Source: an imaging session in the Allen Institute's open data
# An eye movement revives the response to a repeated picture in the upper layers of visual cortex

A mouse sits still while the same photograph flashes in front of it again and again. Of 280 excitatory neurons in a patch of its primary visual cortex, about three answer each flash. When a different photograph appears, about seven answer. But when the photograph stays the same and the mouse flicks its eye in the gap before it, sixteen answer on average. One flash later the circuit is nearly quiet again.

The experiment was built around changes on the screen, yet in this session the animal's own actions moved the cells at least as much. The start of a run roughly doubled their responses, and the end of a run left them depressed for tens of seconds. In quiet rest the circuit added a beat of its own, firing again after the picture had gone. All of this comes from one session in one mouse. Findings from other work and guesses about mechanism are marked as such.

## The circuit and the experiment

The cells lie 175 micrometres below the surface, in layer 2/3. Neurons here receive visual input from layer 4 and the thalamus, excite one another, and send the result to higher visual areas. They are held in check by local inhibitory neurons, which were not labelled.

The mouse, a four-month-old male, had its head fixed and was free to run on a disc. It had been trained to lick for water when a repeating picture changed. On this day the spout was withdrawn and it only watched. The eight photographs were fairly new to it: they were not the training set, and it had met them in just two earlier sessions. For an hour a picture appeared for 250 milliseconds, followed by 500 milliseconds of grey. The picture changed 354 times, and 192 flashes were omitted. Five minutes of grey screen came before and after, and a short film shown ten times closed the session.

The mouse ran for 23% of the hour, typically at 30 centimetres per second, and rested for most of the remainder. It showed little sign of caring about picture changes, which drew no extra eye movements and almost no pupil dilation.

The cells carried the calcium indicator GCaMP6f and were imaged 31 times a second. They were found by their activity, so neurons that stayed silent all session are not among the 280. A cell is called active here when it produces a detectable calcium event. Single spikes are often missed, so counts of active cells are lower limits, and they exaggerate ratios compared with plain fluorescence. The glow of the surrounding axons and dendrites, the neuropil, gives a second measure of local activity. Both signals began to rise within about 80 milliseconds of picture onset. Error bars in the figures are standard errors.

## 1. Many cells respond, but few do so on any one flash

Three quarters of the cells, 212 of 280, responded to at least one picture, and 126 of those responded to only one or two. The typical responsive cell was active on just 5% of the showings of its best picture. Only four cells answered more than half the time, and 14 cells supplied half of all evoked activity. Even so, the population's fluorescence identified the picture on 78% of single repeats, where guessing gives 12.5%.

The quiet cells were not simply unresponsive. Of the 68 with no clear response to the photographs, 37% followed the film reliably, as did 30% of the others. A cell's activity during the photographs hardly predicted its activity during the film (correlation 0.09). The likely explanation is the usual one for this layer: narrow tuning and strong inhibition leave most cells below threshold for most scenes.

## 2. A saccade renews the response to an unchanged picture

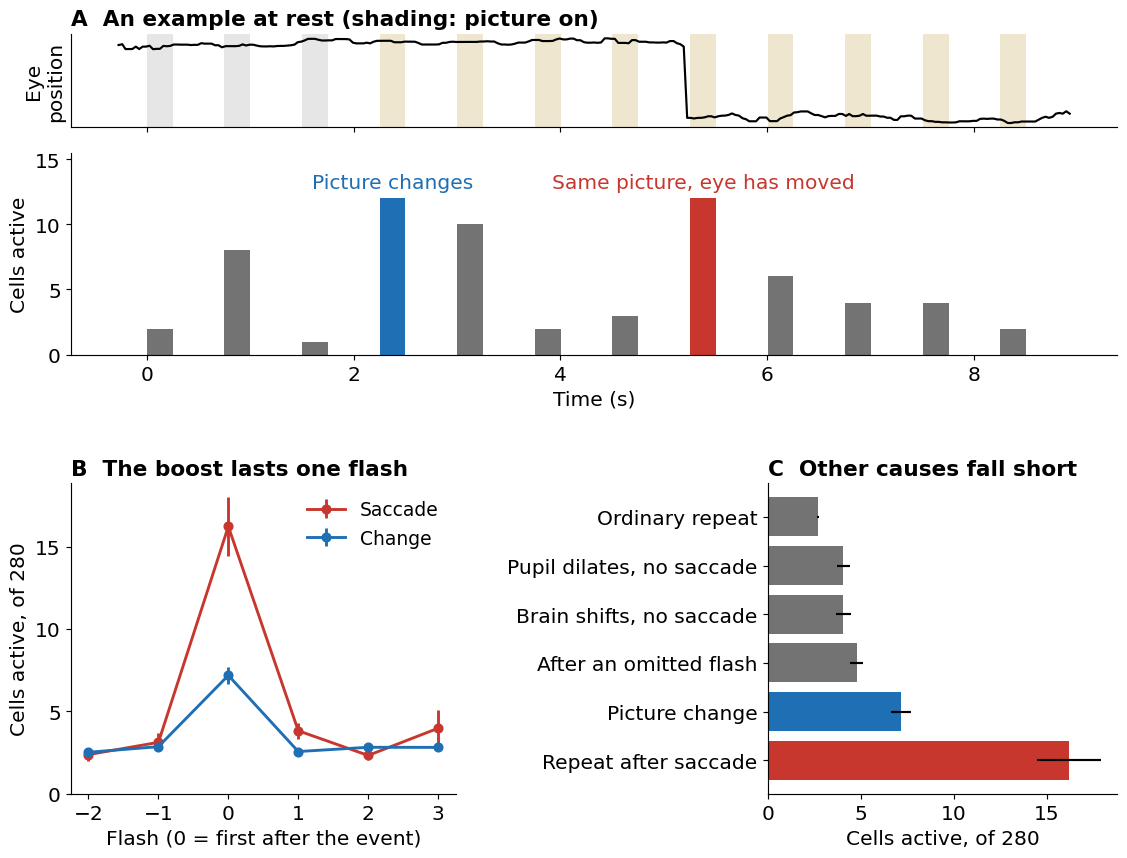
The mouse made 242 saccades, or rapid eye movements, during the hour, mostly horizontal. On 141 occasions one fell in the grey gap just before a repeat, so that the same picture returned to a different place on the retina.

At rest, an ordinary repeat activated 2.7 cells while the picture was on, a picture change 7.2, and a repeat after a saccade 16.2 (57 cases). The medians were 2, 5 and 12. Cell-body fluorescence gave the same order with smaller steps: a change doubled the response and a saccade raised it 2.7-fold. In the neuropil, both roughly doubled it. During running the two recruited similar numbers, with 20 cells for a change and 18 for a saccade, against 3.7 for a repeat. The boost was spent almost at once. At rest, the next flash after a saccade recruited 3.8 cells and the one after that 2.3.

The extra activity was specific to the picture. The cells that gained from a saccade tended to be those that gained when that same picture arrived as a change. The two patterns correlated at 0.48, against 0.07 for different pictures. A simple readout trained to spot changes from the population flagged 58% of real changes and 19% of ordinary repeats. It flagged 57% of repeats that followed a saccade. The two surges were not identical, however: a readout trained to tell them apart was right 73% of the time, where guessing gives 50%.

Resting saccades usually came with a widening pupil and a small shift of the brain, so they may belong to a larger movement of the face or body. Yet pupil dilations of at least the same size without a saccade gave only 4.1 active cells, as did shifts of the brain without a saccade, and the two together gave about six. Saccades on the long grey screen raised the count from 1.3 to 3.7, a real response but far short of the surge. On the seven occasions when a saccade was followed by an omitted flash, an average of one cell responded. The surge needed both the saccade and the picture.

The probable mechanism is adaptation tied to position on the retina. Modelling of this task suggests that synapses weakened by one flash can serve as the memory against which the next is compared (Hu and colleagues, 2021). A saccade would route the picture through rested synapses, just as a new picture does.

That may not be the whole story. Barely detectable eye movements recruited about seven cells, but among clear saccades size made no difference, perhaps because all were large enough to escape adaptation. Timing seemed to matter: at rest, saccades in the last 250 milliseconds before the flash recruited 20 cells and earlier ones 12, although with so few cases the gap is uncertain. Rested synapses should not lose their advantage so quickly. Other work shows that the pulvinar, a thalamic nucleus, sends visual cortex a non-visual signal with each saccade (Miura and Scanziani, 2022). A reasonable guess is that such a signal briefly amplifies input that is already fresh. In either case, a surge in these cells does not by itself mean that the world has changed.

## 3. Cells fire in order, and the earliest are the most sensitive to change

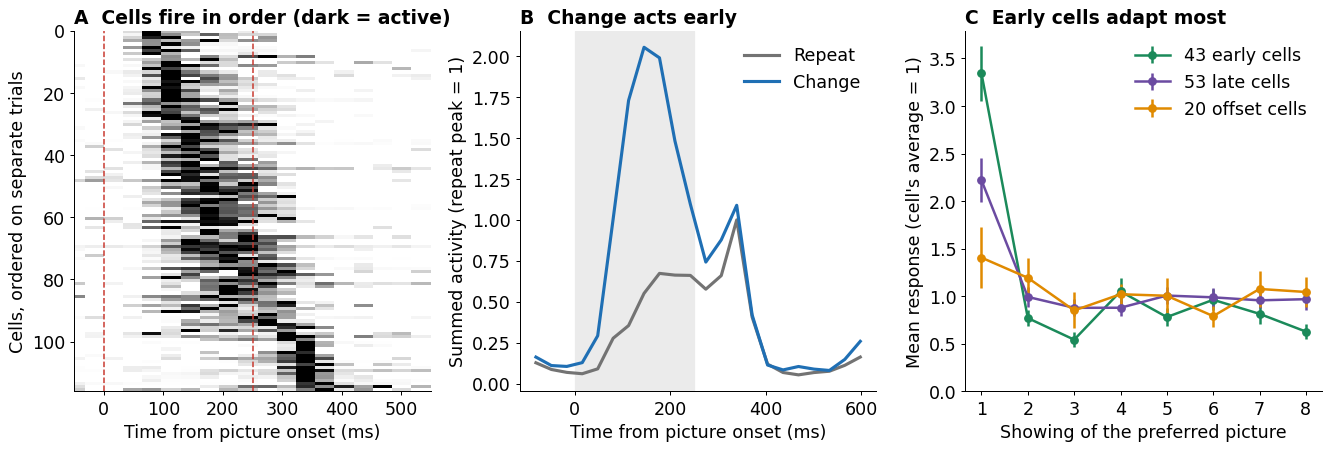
Among the 116 cells that answered at least 5% of the showings of their best picture, each had its own moment. Forty-three peaked early, between 80 and 160 milliseconds after onset. Fifty-three peaked later, up to 290 milliseconds. Twenty waited for the picture to vanish, most of them peaking about 90 milliseconds after its offset. The early and late cells form a continuum, while the offset cells stand apart. The order held across separate halves of the trials, with a rank correlation of 0.81.

A cell's place in this order predicted its sensitivity to change. The median early cell responded 4.6 times more strongly when its picture first appeared than on later repeats. For late cells the factor was 2.0, and for offset cells 0.9, although a few offset cells favoured changes and lift that group's mean in the figure. In fluorescence the factors were 2.0, 1.6 and 0.8. The link was loose from cell to cell, but clear in the summed activity of all 280, where a change multiplied the early phase by 4.2 and the offset phase by only 1.1.

At rest, adaptation was essentially complete after one showing. The second flash of a picture recruited 2.7 cells, and so did the tenth. During running a slower decline continued, from 4.9 cells to 3.5. The sharp peak in summed activity after a repeated picture disappeared was largely the work of two vigorous offset cells, which supplied half of it. Without them, activity peaked while the picture was on.

One interpretation is that early cells depend on fast feedforward synapses that weaken with use, while later cells draw on input that is better sustained. Offset cells may be driven by the reversal of local contrast as the screen returns to grey, or by release from inhibition. The recording cannot choose between these.

## 4. The boost from running fades before the run ends

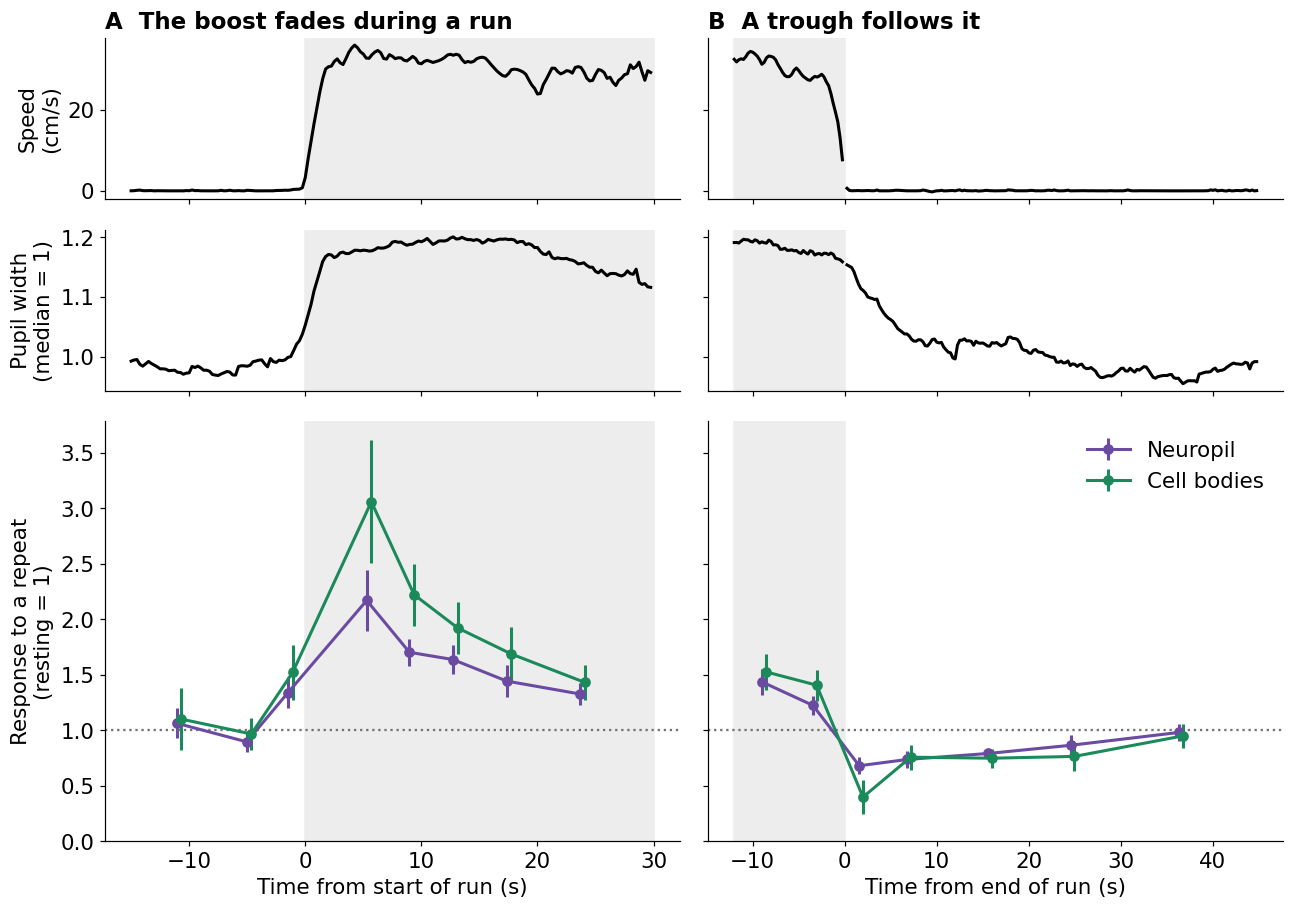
Running is well known to strengthen responses in mouse visual cortex. Here the effect depended on how long the mouse had been running. It made 22 runs lasting about 20 seconds or more. In their first ten seconds, with flashes near saccades left aside, cell-body fluorescence responded to repeats at 2.4 times the resting level. Between 15 and 30 seconds into the run the factor was down to 1.6. Runs were commoner early in the hour, when all responses were larger, and allowing for this gives 2.0 and 1.3. The neuropil response fell from 1.9 to 1.4 times its resting level, declining in 17 of the 21 runs that could be compared. The number of active cells fell all the way back to its resting value.

Speed barely differed between these periods, at 32 and 30 centimetres per second, and the pupil was on average equally wide. The decline in fluorescence was, however, smaller and statistically uncertain when only fast running was counted.

The aftermath was more consistent. In the 15 seconds after the mouse stopped, responses sank to 61% of the resting level in cell bodies and 69% in the neuropil. The neuropil showed this trough after 21 of 22 runs, and recovery took roughly half a minute. Gaze direction and slow drift did not account for it. The pupil was still enlarged when the trough was deepest, so a wide pupil could accompany either the strongest or the weakest responses.

Cells did not all move together. Running significantly raised the responses of 72 cells and lowered those of 30, where chance would give about seven of each. These preferences largely survived matching for gaze direction. The picture became easier to identify from fluorescence, on 87% of repeats during running against 76% at rest, though not from detected events alone.

Other work offers a candidate for the fading. Noradrenaline axons in cortex become active at the start of locomotion and then decline, whereas acetylcholine axons stay active throughout (Reimer and colleagues, 2016). The boost here could combine a passing noradrenergic part with a smaller, steady cholinergic part. The trough might be adaptation built up during the run and exposed when the boost is withdrawn. Both ideas are guesses.

## 5. At rest, the circuit echoes the picture

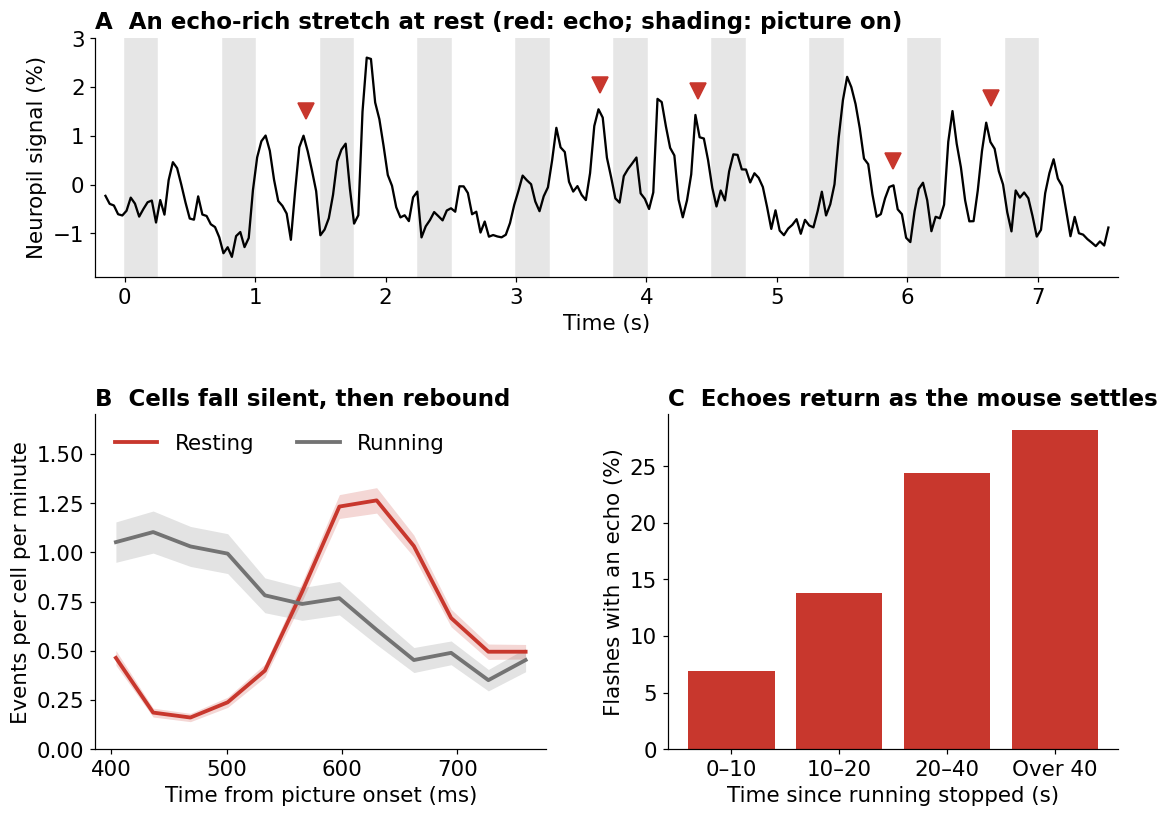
When the mouse rested, activity did not simply die away between flashes. The cells fell almost silent about 470 milliseconds after picture onset, at 0.16 events per cell per minute. They then rebounded to 1.3 events per minute at around 620 milliseconds, with nothing on the screen. During running there was neither silence nor rebound.

In the neuropil this echo could be seen on single trials. It followed 21% of resting flashes, by a standard set so that only 1% of running flashes met it. It needed a picture, since only 4% of omissions at rest produced one, and it was just as common when the brain was motionless. It grew more likely as the mouse settled, from 7% of flashes in the first ten seconds after running to about a quarter once twenty seconds had passed. Echoes were also rarer with a wide pupil, but mainly because the pupil stayed wide after a run. Once the mouse had settled, pupil size made little difference. The picture did matter, with rates from 8% to 39% across the eight.

Nineteen cells took part reliably, although only one or two cells fired in an average echo. None of the nineteen belonged to the offset group, even though offset cells had fired most recently. Instead the echo faintly resembled the opening response to the picture just shown, with a pattern correlation of 0.35, against 0.08 for other pictures. It was a poor memory, identifying the picture on only 18% of single echoes, and it had no consistent effect on the next response.

The echo trails the offset peak by about 290 milliseconds, which would be one cycle of a rhythm near 3.5 per second. Visual stimuli are known to evoke oscillations at 3 to 5 cycles per second in mouse visual cortex (Einstein and colleagues, 2017), and these have been tied to the loop between thalamus and cortex (Nestvogel and McCormick, 2022). The echo may be one beat of that rhythm, in which inhibition silences the loop and a rebound re-excites it. If so, it died quickly: when the next flash was omitted, at most a faint second beat followed. The thalamus was not recorded, so this remains an inference.

## 6. Omissions excite almost no cells, and few cells are visibly suppressed

When an expected flash failed to appear, activity dropped to 15% of its usual level, about the rate on the opening grey screen. Only five cells were more active during omissions than during flashes, and they fired on just 5% to 17% of omissions. Three others were active on the long grey screens but dropped to about a fifth of that level, or less, during the hour of pictures. Such cells may be held down by inhibition that the pictures recruit. True suppression is probably more widespread, because calcium imaging cannot show inhibition of a cell that is already silent.

The flash after an omission recruited 4.8 cells at rest, between the 2.7 of a repeat and the 7.2 of a change. That is what partial recovery from adaptation would produce. Nothing in these excitatory cells required an explicit prediction of the missing picture.

## 7. Rare bursts follow changes and saccades, and cells are otherwise nearly independent

Fifteen or more cells fired together on 195 of the 4,612 flashes. Picture changes accounted for 61 of these bursts. Another 81 were repeats with a saccade just before or during the picture, although such repeats made up under 5% of flashes. Without a record of the eye, the largest share of the bursts would have looked like internal noise.

Otherwise the cells were nearly independent. Among the 116 more dependable responders, trial-to-trial fluctuations in events correlated at 0.031 on average, and at only 0.009 on ordinary repeats at rest. The drop was smaller in fluorescence, from 0.015 to 0.011.

At rest, cells preferring the same picture correlated at 0.021, three times the value for other pairs. They were scattered across the patch, and beyond immediate neighbours distance made little difference. Similarly tuned layer 2/3 cells are known to connect and share inputs, but these correlations need not reflect such wiring. Cells that prefer one picture fire on the same flashes, so any swing in the responsiveness of the whole patch moves them together. Such swings, tracked by the neuropil, were enough to reproduce more than half of their correlation and the same threefold ratio.

## What this session suggests

In this patch of cortex, the response to a picture depended on whether the picture had just changed or the eye had just moved, and on where the mouse was in its cycle of running and resting. A single mechanism, adaptation tied to position on the retina, could explain much of the first two effects. The clearest change signal lay in the first 160 milliseconds, and the mouse's own saccades could produce a similar one. Because the animal was only watching, the session cannot say whether it would have mistaken those saccades for changes. It does yield a prediction: unless the brain discounts the eye movement or reads the finer differences between the two surges, a mouse performing the task should lick in error more often on the flash that follows a saccade.

